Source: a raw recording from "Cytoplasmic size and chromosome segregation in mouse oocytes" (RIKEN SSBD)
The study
The authors artificially halve or double the cytoplasm of mouse oocytes, film them alongside controls, and ask whether cytoplasmic size affects the spindle, which has no centrosomes, and chromosome segregation in meiosis I.

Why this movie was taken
It is one live recording of many, made so that oocytes of different cytoplasmic size could be compared; the file name links it to Figure 1C. Whether this oocyte is halved, doubled or a control was not recorded, nor was its stage at the first frame. Left panel: confocal fluorescence, maximum projection of 11 planes 4 µm apart; green (EGFP) is probably spindle microtubules and magenta (mCherry) probably chromosomes, both inferred because the archive names no markers. Right panel: transmitted light, middle plane only. 198 frames, about 5.04 min apart, 0 to 993.3 min; 0.119 µm per pixel, field 53 µm. 22 frames are missing and black. Jumps of the whole field are probably the microscope re-centring. Images are smoothed (gamma 0.8), with a fixed contrast per channel, so a weak channel may show mostly background; bleaching is uncorrected. The projection hides depth.

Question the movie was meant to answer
How do the green and magenta signals change in form, position and timing in this oocyte, for comparison with oocytes of other cytoplasmic sizes?

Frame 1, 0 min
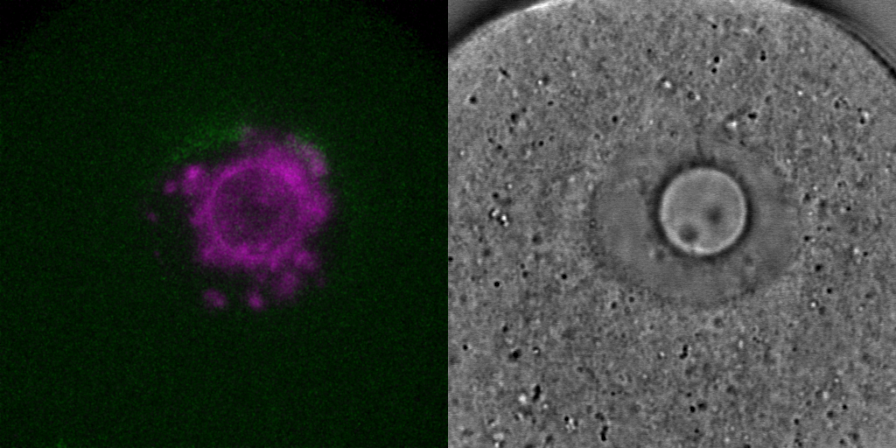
This is a fully grown mouse oocyte still in prophase I arrest, or only just leaving it. Its large nucleus, the germinal vesicle, is a smooth oval about 24 µm long that excludes the granular cytoplasm, and it holds a single round nucleolus about 10 µm across. The chromatin, reported by the probable chromosome marker, wraps the nucleolus as a ring, with further clumps out in the nucleoplasm. In other work, this surrounded-nucleolus arrangement marks transcriptionally quiet oocytes competent to mature.

The probable microtubule marker shows no spindle, only a faint haze along one side of the nucleus, perhaps microtubules near organizing centres there. The nuclear border still looks continuous, though softer in places, so breakdown may be near.

Normally, when Cdk1 activates, the envelope breaks down, chromosomes condense into bivalents, and many acentriolar organizing centres, with chromatin-driven nucleation, build a microtubule mass that becomes bipolar. The spindle then moves to the cortex, and anaphase sends half the chromosomes into a small polar body.

The experiment asks whether cytoplasmic volume, which supplies and dilutes spindle and checkpoint components, alters this assembly and segregation. The cell extends beyond the field, so its size class cannot be read here.

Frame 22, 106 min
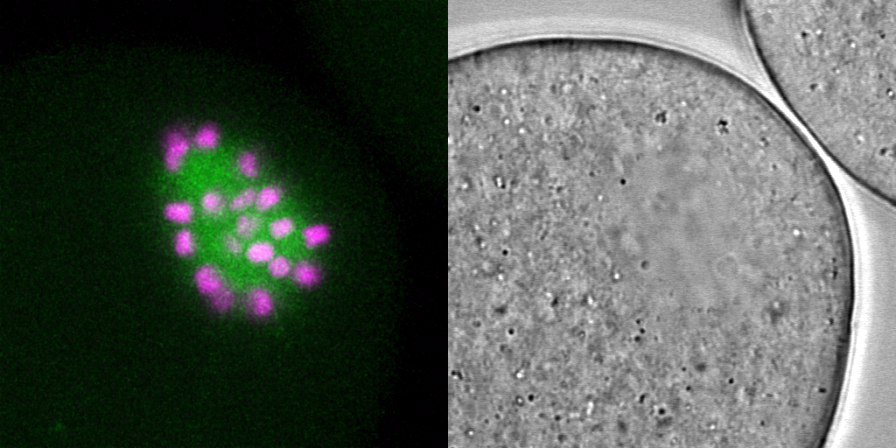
The oocyte has left prophase arrest and built an early prometaphase microtubule mass. At 20 min the nucleus persists, but its chromatin is condensing into threads around a still-ringed nucleolus. By 25 min the nuclear outline has blurred, the nucleolus has lost its sharp edge and the chromatin has collapsed onto what remains of it; by 35 min the chromosomes form a tangled cluster. Envelope breakdown therefore falls between 20 and 25 min, presumably driven by Cdk1.

Microtubule signal surrounds that cluster by 50 min and strengthens greatly by 71 min. This fits nucleation promoted by chromatin through Ran-GTP, plus organizing centres, which are not resolved here. From 71 to 106 min the clump opens into nearly 20 compact bodies, probably the 20 bivalents, many at the edge of the microtubule mass. Other mouse oocyte studies describe outward movement onto the surface of the microtubule ball; the projection cannot tell whether the central ones lie on or inside it.

No clear poles or metaphase plate are visible yet.

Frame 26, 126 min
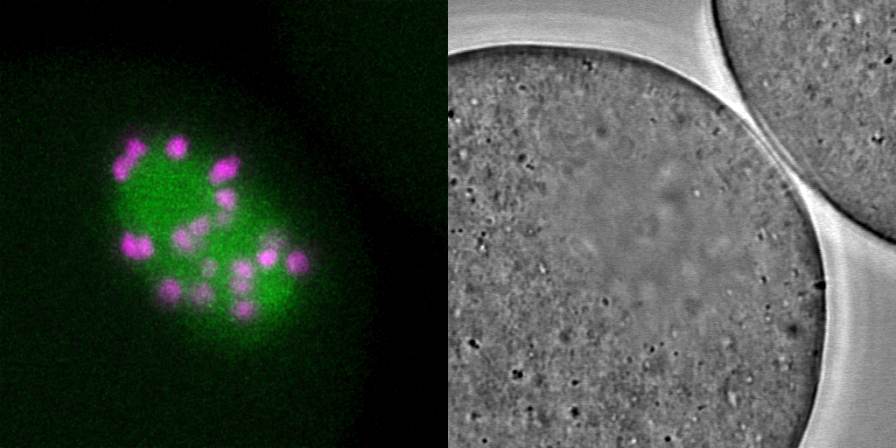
The oocyte is enlarging its microtubule mass and starting to lengthen it, probably the first step from a ball toward a bipolar spindle. Its long axis grows from roughly 24 to 29 µm. A broad lobe at one end is largely cleared of chromosomes, and by 121 to 126 min microtubule signal also bulges past the chromosomes at the opposite end. In other mouse oocyte work, kinesin-5 slides antiparallel microtubules apart and organizing centres sort toward two ends; neither is visible here, and the ends remain broad, not focused poles.

The bivalents spread with the mass, many along its outline, and shift only gradually between frames. One group stays at the far end throughout, so there is still no metaphase plate, and stable end-on kinetochore attachment has probably not been reached. The granule-poor cytoplasm around the mass persists, consistent with larger organelles being excluded. The mass and the cell edge shift together, so this is not spindle migration.

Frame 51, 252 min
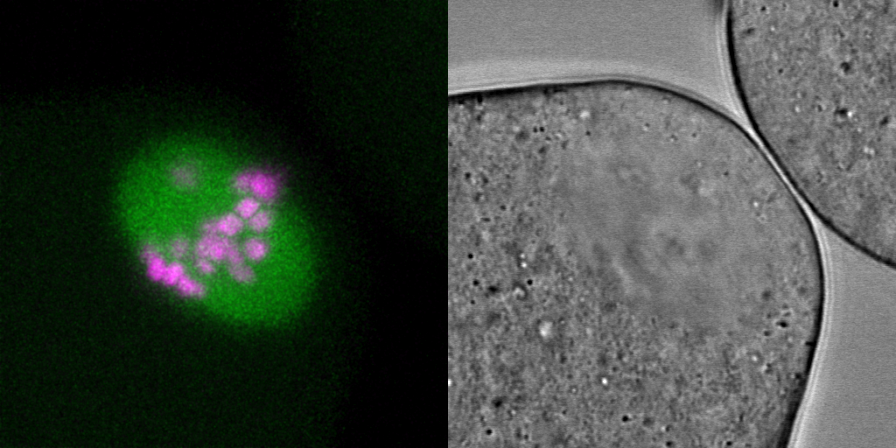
The oocyte has turned its irregular microtubule mass into a smoother, bipolar-shaped spindle and is now gathering most bivalents at its equator, in late prometaphase. Through 146 and 166 min many bivalents still line the outline of the elongating mass. By 192 min one half is nearly cleared, but they remain scattered at 212 min. The main change comes by 232 min, when most form a broad band across the long axis, tighter by 252 min. Several bivalents at 232 min are stretched along the spindle axis, suggesting that kinetochores are pulled from opposite ends; kinetochore fibres are not resolved.

The spindle shortens slightly to about 30 µm after lengthening past 33 µm, and its ends stay broad, as expected without centrosomes. One dim body remains off the band near one pole, probably an unaligned bivalent near the edge of the imaged depth. The plate is therefore incomplete. No clear migration toward the cortex or separation of homologs is seen.

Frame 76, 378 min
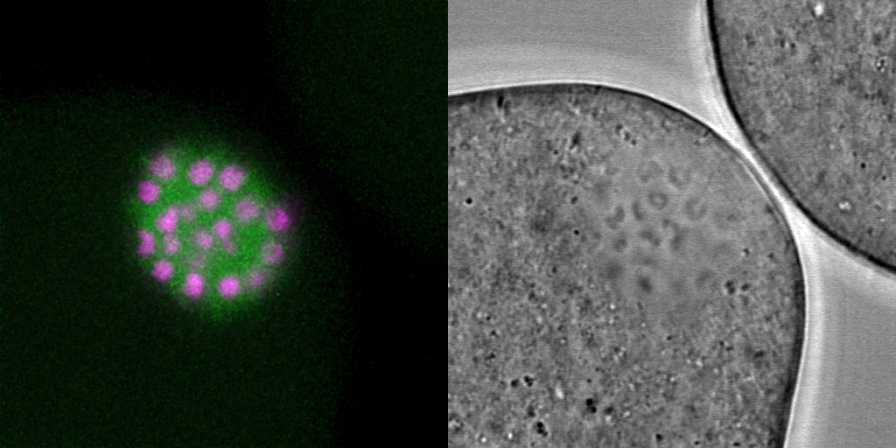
The oocyte has probably completed, or nearly completed, its metaphase I plate and is holding it, now seen end-on. At 272 min the bivalents form an open band across the spindle and the stray body near one pole is no longer visible, so it has probably joined them. By 338 min the spindle outline is round, about 20 µm across, close to its earlier width, and about 20 bodies spread as a disc. Many are sharp together in the single transmitted-light plane, which favours a plate facing us over bivalents scattering back into a ball.

The spindle turned, or the whole oocyte rolled, between 272 and 338 min; the frames cannot separate these. Neighbouring bivalents then largely keep their arrangement to 378 min, as expected if opposing kinetochore pulls hold them at the equator. Separating homologs could overlap in this view, but nothing indicates anaphase. Spindle length is hidden, and the weaker microtubule signal may reflect orientation or bleaching rather than disassembly.

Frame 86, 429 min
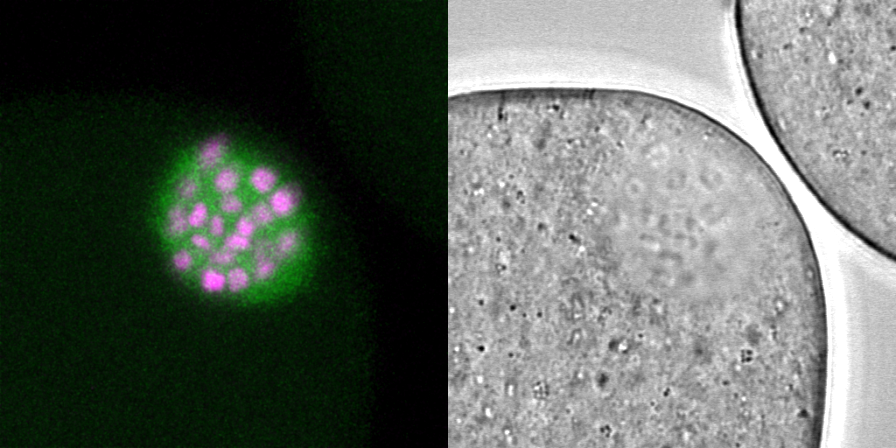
The oocyte is still holding its bivalents in a metaphase I plate, and homologs have not visibly separated about 400 min after envelope breakdown. At 388 min the plate resolves into about 20 compact bodies, the number expected for intact bivalents. Many keep their neighbours, with local shifts and overlaps, and no two sets draw apart. In other work, mouse oocytes often stay in this state for hours while attachments mature and the spindle checkpoint restrains APC/C; this movie does not report either.

The spindle probably tilts slightly. From about 393 to 413 min the projected bivalents crowd along one direction, and microtubule signal appears beyond them on two opposite sides, chiefly one by 429 min. Its reappearance at the rim fits a change of orientation, but the spindle's total signal has not returned to its level near 250 min, so some real loss or bleaching is not excluded. Some reshuffling of bivalents within the plate could also contribute.

The spindle keeps a similar distance from the nearby visible cell edge, so no sideways migration is evident; movement along the viewing axis would be hidden.

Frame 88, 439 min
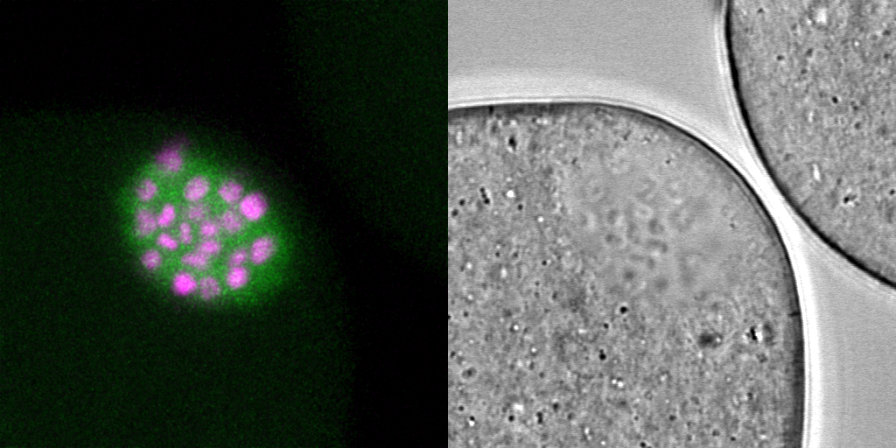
The oocyte is still holding metaphase I, with no sign of homolog separation over these ten minutes. About 20 chromosome bodies remain spread across the tilted plate, and most keep the same neighbours at 429, 434 and 439 min. This is what bivalents held under balanced, opposing kinetochore pulls would probably look like, although neither attachments nor tension is reported here.

Small shifts continue. The bivalent at the rim nearest the upper cell edge moves about 1 µm inward relative to the others by 434 min, then partly back out by 439 min, with no net outward movement, while a pair on the opposite flank changes its overlap. These shifts could be oscillation along the hidden spindle axis, seen obliquely, or slight rocking of the spindle.

Microtubules still extend past the chromosomes, mainly on the side facing the lateral cell edge, so the spindle is not visibly disassembling. Most of its displacement is shared with the cell edge, which gives no clear evidence of migration to the cortex.

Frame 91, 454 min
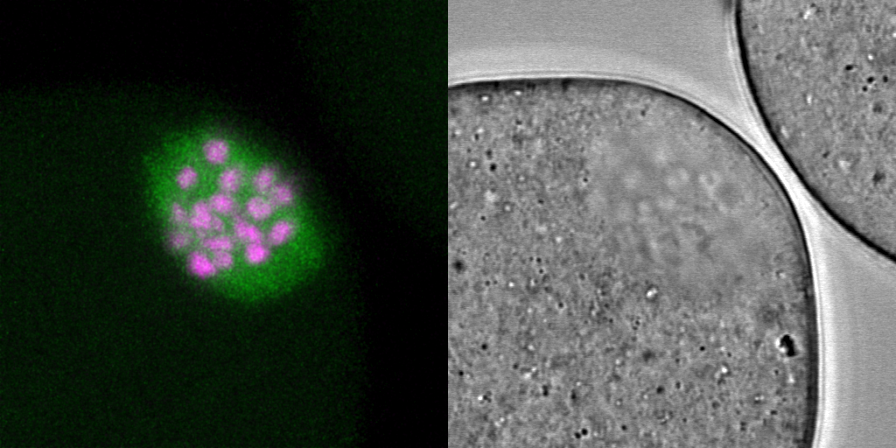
The oocyte is still in metaphase I, and its spindle is probably tilting further from the end-on view rather than entering anaphase. Microtubules extend farther past the bivalents on two opposite sides by 454 min, most broadly toward the lateral cell edge, while the plate narrows modestly and some bivalents overlap. In transmitted light, bivalents across the plate were similarly dark at 439 min, but by 454 min those nearer the upper edge look bright and those farther away dark. This suggests the two sides lie at different depths, as a tilted plate would.

The bivalent at the upper rim moves about 1 µm toward the group, so small oscillations may add to the tilt. No two chromosome sets draw apart.

After allowing for the moving cell edge, spindle and bivalents lie less than about 1 µm closer to the cortex than at 439 min. That is too little to call migration, and rotation bringing a pole into view could explain it.

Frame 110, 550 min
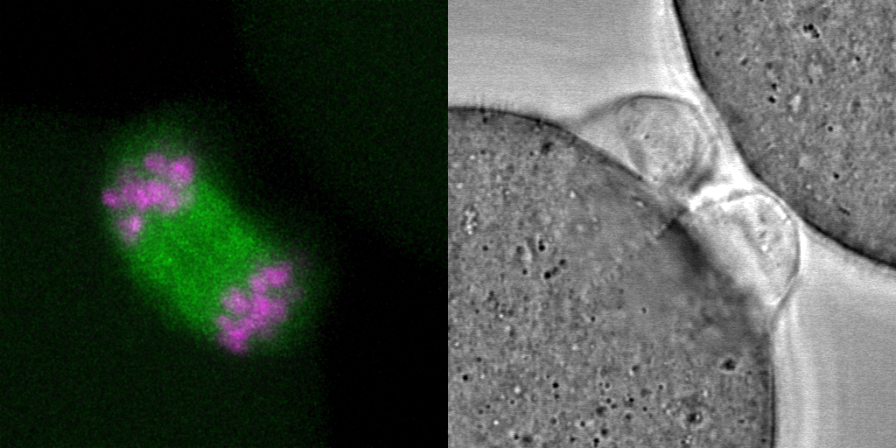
The oocyte has entered anaphase I, separating its homologs on a spindle that lies roughly parallel to the nearby cortex. As the spindle turns more side-on by 504 to 514 min, the bivalents form a band across its long axis, confirming the tilted-plate reading. The spindle is then about 28 µm long, slightly shorter, narrower and weaker than at 252 min, so orientation alone does not explain its dimming. It tilts again, and the bivalents remain one group at 539 min. By 544 min two sets lie about 10 µm apart, and by 550 min about 18-19 µm, with microtubules filling the space between and no obvious laggard. Homologs therefore separated about 515 to 525 min after envelope breakdown, presumably once APC/C activated separase.

The cortex beside the spindle has not bulged at 544 min. At 550 min it bears two organelle-poor bulges, one near each chromosome set, with a cleft between. In mouse anaphase II, chromatin's Ran-GTP signal patterns cortical actomyosin, and two protrusions rise over the two sets before the spindle rotates and one collapses (PMC8448345). Whether the same happens here is not yet visible, nor is completed cytokinesis.

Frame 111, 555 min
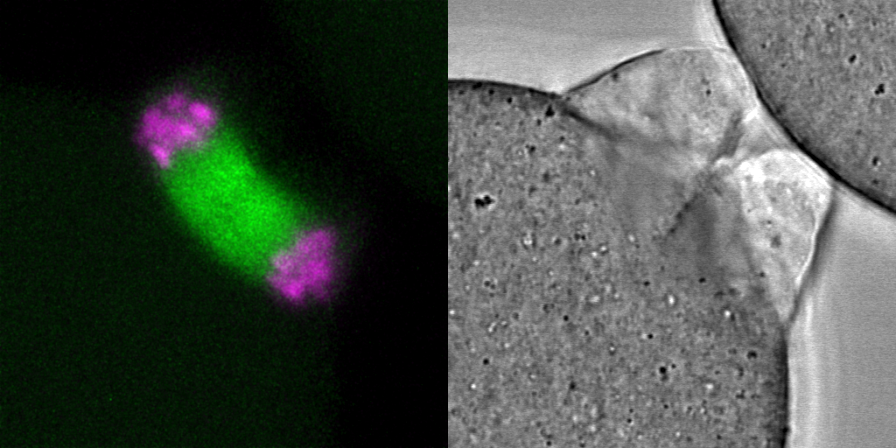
The oocyte is moving from anaphase A-like chromosome pulling into spindle elongation. Over five minutes the two homolog sets move from about 19 to 22.5 µm apart, while each contracts into a compact cap at a spindle end. The microtubule haze beyond the chromosomes has mostly gone. Between them, signal brightens as the spindle narrows, which fits microtubules bundling into a central spindle, where in other cells PRC1 and kinesins crosslink and slide overlaps. Less depth tilt could add to the apparent lengthening. No laggard is visible.

Both cortical bulges enlarge, each with a chromosome set near its base, and a dark line now runs from the cleft across the spindle's middle. This could be a furrow beginning between the sets or the dense overlap zone. The spindle curves slightly around the cleft and lies perhaps 3 to 4 µm nearer the cortex after allowing for cell movement, but its axis has not rotated in the image plane. Neither set has yet been clearly committed to a polar body.

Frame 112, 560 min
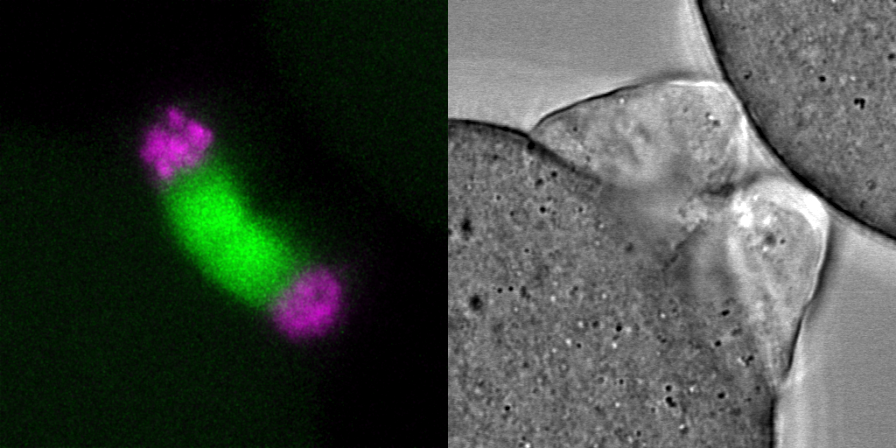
The oocyte is continuing anaphase B-like elongation, with each homolog set now moving into its own cortical bulge. The sets go from about 22.5 to 24.5 µm apart, a smaller step than in the previous interval, while the spindle narrows modestly and its microtubule signal brightens. This fits midzone microtubules packing together as they slide, though a change in tilt or depth could contribute. Microtubules end at the inner face of each compact set, and no laggard lies between.

The spindle now has a shallow notch on its cortical side, next to the inner end of the cleft. Actomyosin ingression may be pressing there, as a furrow would, but the opposite side is not indented and no division is complete.

Both bulges broaden along the cortex. Relative to the cell edge, the upper set moves perhaps 2 µm outward, and the spindle axis turns only a few degrees. With both ends still near the cortex, which set will be expelled remains undecided.

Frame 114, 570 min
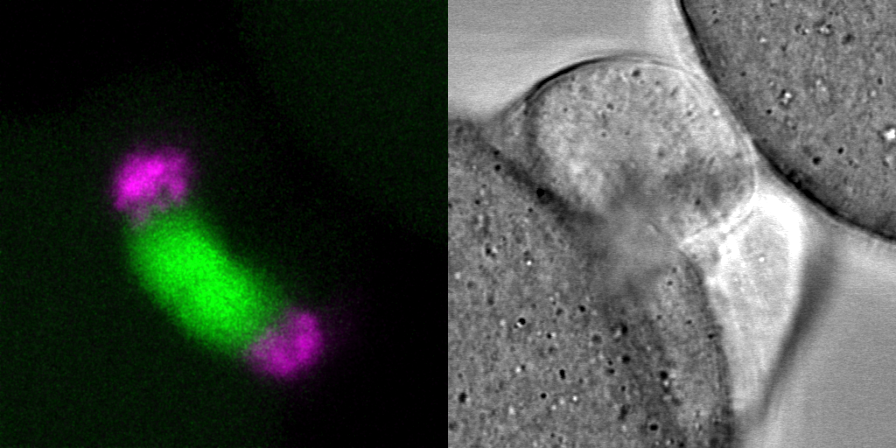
The oocyte still carries two protrusions, and neither homolog set is yet committed to a polar body. The upper bulge rounds up, gains granules and narrows at its base by 570 min, as if cytoplasm flows in while actomyosin tightens there. A dark boundary now also cuts in between this bulge and the oocyte on the side away from the original cleft. The lower bulge lengthens along the cortex by 565 min and is still as long at 570 min. It then looks paler and softer-edged, but so does the cell margin around it, so a focal shift or the start of a roll explains this better than retraction.

Anaphase B-like elongation has nearly stalled: the homolog sets stay about 25 µm apart. The upper set lies at the base of the larger bulge and the lower at the base of the other, so bulge size alone does not show which set will be expelled. The central spindle remains bright and continuous, and its notch softens rather than deepens, so cytokinesis is incomplete.

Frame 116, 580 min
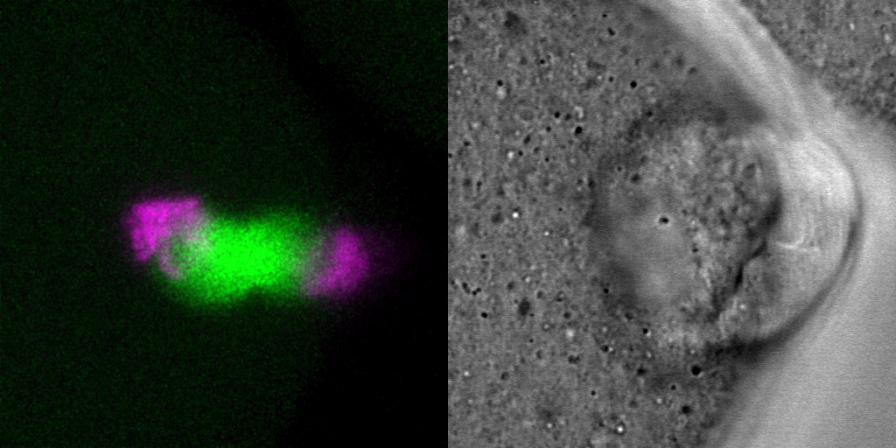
The oocyte is still in late anaphase with its two homolog sets joined by a central spindle, and the spindle has swung by about 40° in projection so that one set points outward. Either the spindle has rotated, as it does in mouse anaphase II when one set is turned into the polar body (PMC8448345), or the oocyte has rolled; a ten-minute gap and a change of focus leave both open. The projected distance between the sets falls from about 25 to 21 µm, and the brighter set opens into a hooked cap overlapping the microtubules. Both fit a spindle tilted in depth better than chromosomes moving back together, though some real shortening is possible.

Brightness and the direction of the swing suggest that the earlier upper set is now the inner one. It lies within a rounded, coarsely textured region that may be the larger bulge overlying the cell body, while the other set sits in a clear protrusion at the edge. If so, both bulges persist.

A dark crease between these regions meets a small notch in the spindle, and the opposite side is slightly waisted. This may be furrow ingression, but microtubules remain continuous, so cytokinesis is incomplete.

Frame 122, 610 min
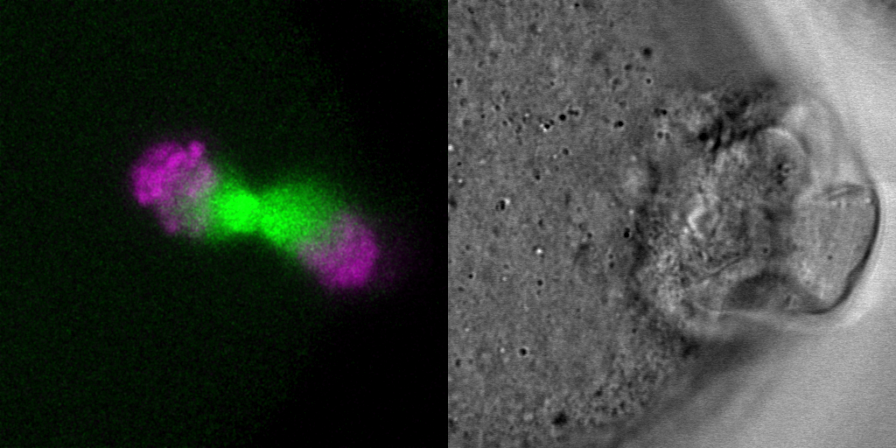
The oocyte has begun constricting its division site tightly, squeezing the central spindle into an hourglass in late anaphase to telophase I. The notch present at 580 min deepens, a facing notch becomes clear from about 590 to 600 min, and by 610 min the waist has fallen from roughly 8.5 to 5.5 µm. Indentation from both sides fits an actomyosin ring compacting midzone microtubules. A thin, dimmer line at the waist may be the dense overlap of an early midbody, but signal still spans it, so abscission has not occurred.

The projected distance between the homolog sets dips to about 18 µm at 585 to 590 min and returns to about 22 µm by 610 min, most simply a changing tilt; no laggard appears. The inner set rounds up near the granular cytoplasm; the outer lies in the clear protrusion, whose surface folds and changes shape repeatedly, suggesting active cortical contractions. The spindle axis turns about 11° in projection.

If my tracking is right, the former lower set is now the likelier one to enter the polar body.

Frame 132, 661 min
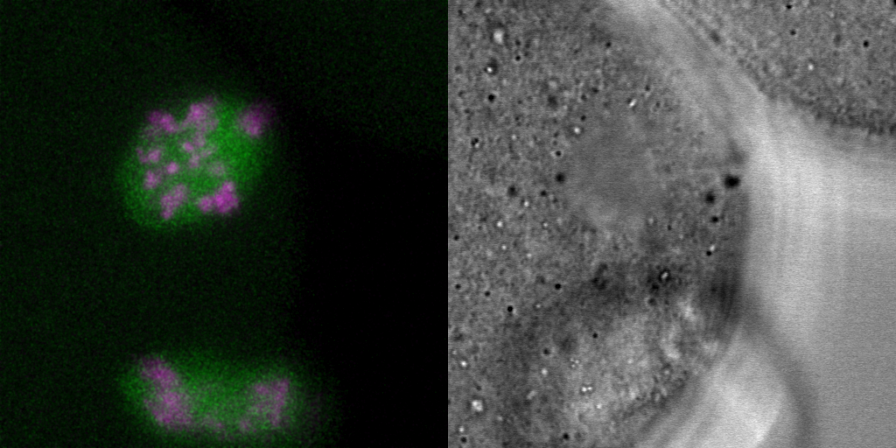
The oocyte is completing first polar body extrusion and passing straight toward meiosis II. By 625 min the furrow has squeezed the central spindle to a waist of about 2 µm, with a small bright knot on the oocyte side, probably compacted midbody microtubules. The bright midzone then collapses: at 630 min only a faint tapering tip points across the gap, and by 640 min no microtubule bridge is visible. A rounded, organelle-poor polar body about 23 µm across bulges out by 645 min. Membrane abscission itself is not reported.

The inner set starts loosening by 620 min, before the bridge is lost, and by 640 min its compact bodies, presumably dyads, are already scattered over their own microtubule mass, which is roundish and about 16 µm wide at 661 min, within a granule-poor zone of oocyte cytoplasm. This resembles early meiosis II spindle assembly, which in other work follows Cdk1 reactivation without an intervening nucleus; none is seen here.

The polar-body set also stays condensed, splitting into two main clusters flanking its own microtubules. The masses' wider spacing at 661 min probably reflects rolling or polar-body displacement, not renewed spindle elongation. The oocyte's retention of the inner set supports my 610 min reading.

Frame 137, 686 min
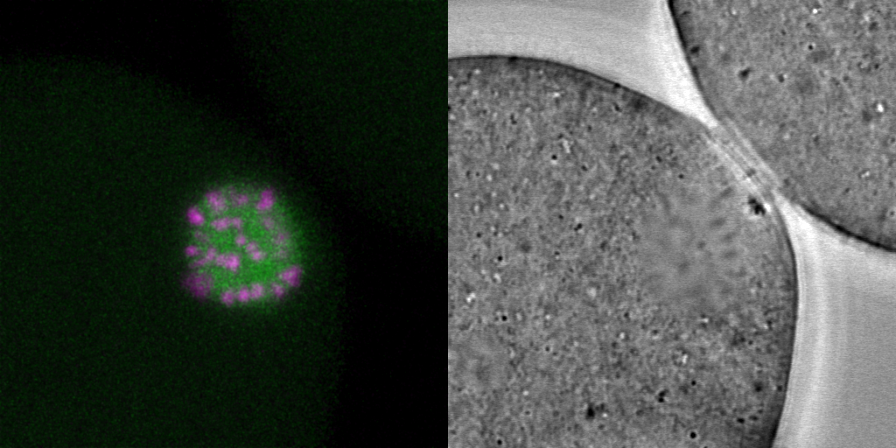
The oocyte is gathering its retained chromosomes into a more ordered meiosis II array, probably a forming plate seen nearly end-on. The microtubule mass rounds and narrows from about 16 to 13-14 µm by 686 min, and the body standing off to one side at 661 min is no longer separate. By 671 to 676 min compact bodies, presumably dyads, form much of a rim with others inside; most then keep their neighbours to 686 min.

At 681 to 686 min many are visible together in the single transmitted-light plane, favouring a disc over a ball. A prometaphase belt of chromosomes around microtubules would look similar, and turning of the spindle could explain part of the narrowing. Poles and sister attachments are not visible.

The organelle-poor spindle zone lies close under the cortex beside the neighbouring oocyte. The polar-body chromosomes remain condensed, loosely clustered and without a visible nucleus until they leave the field after 676 min, through recentring and refocusing rather than degeneration.

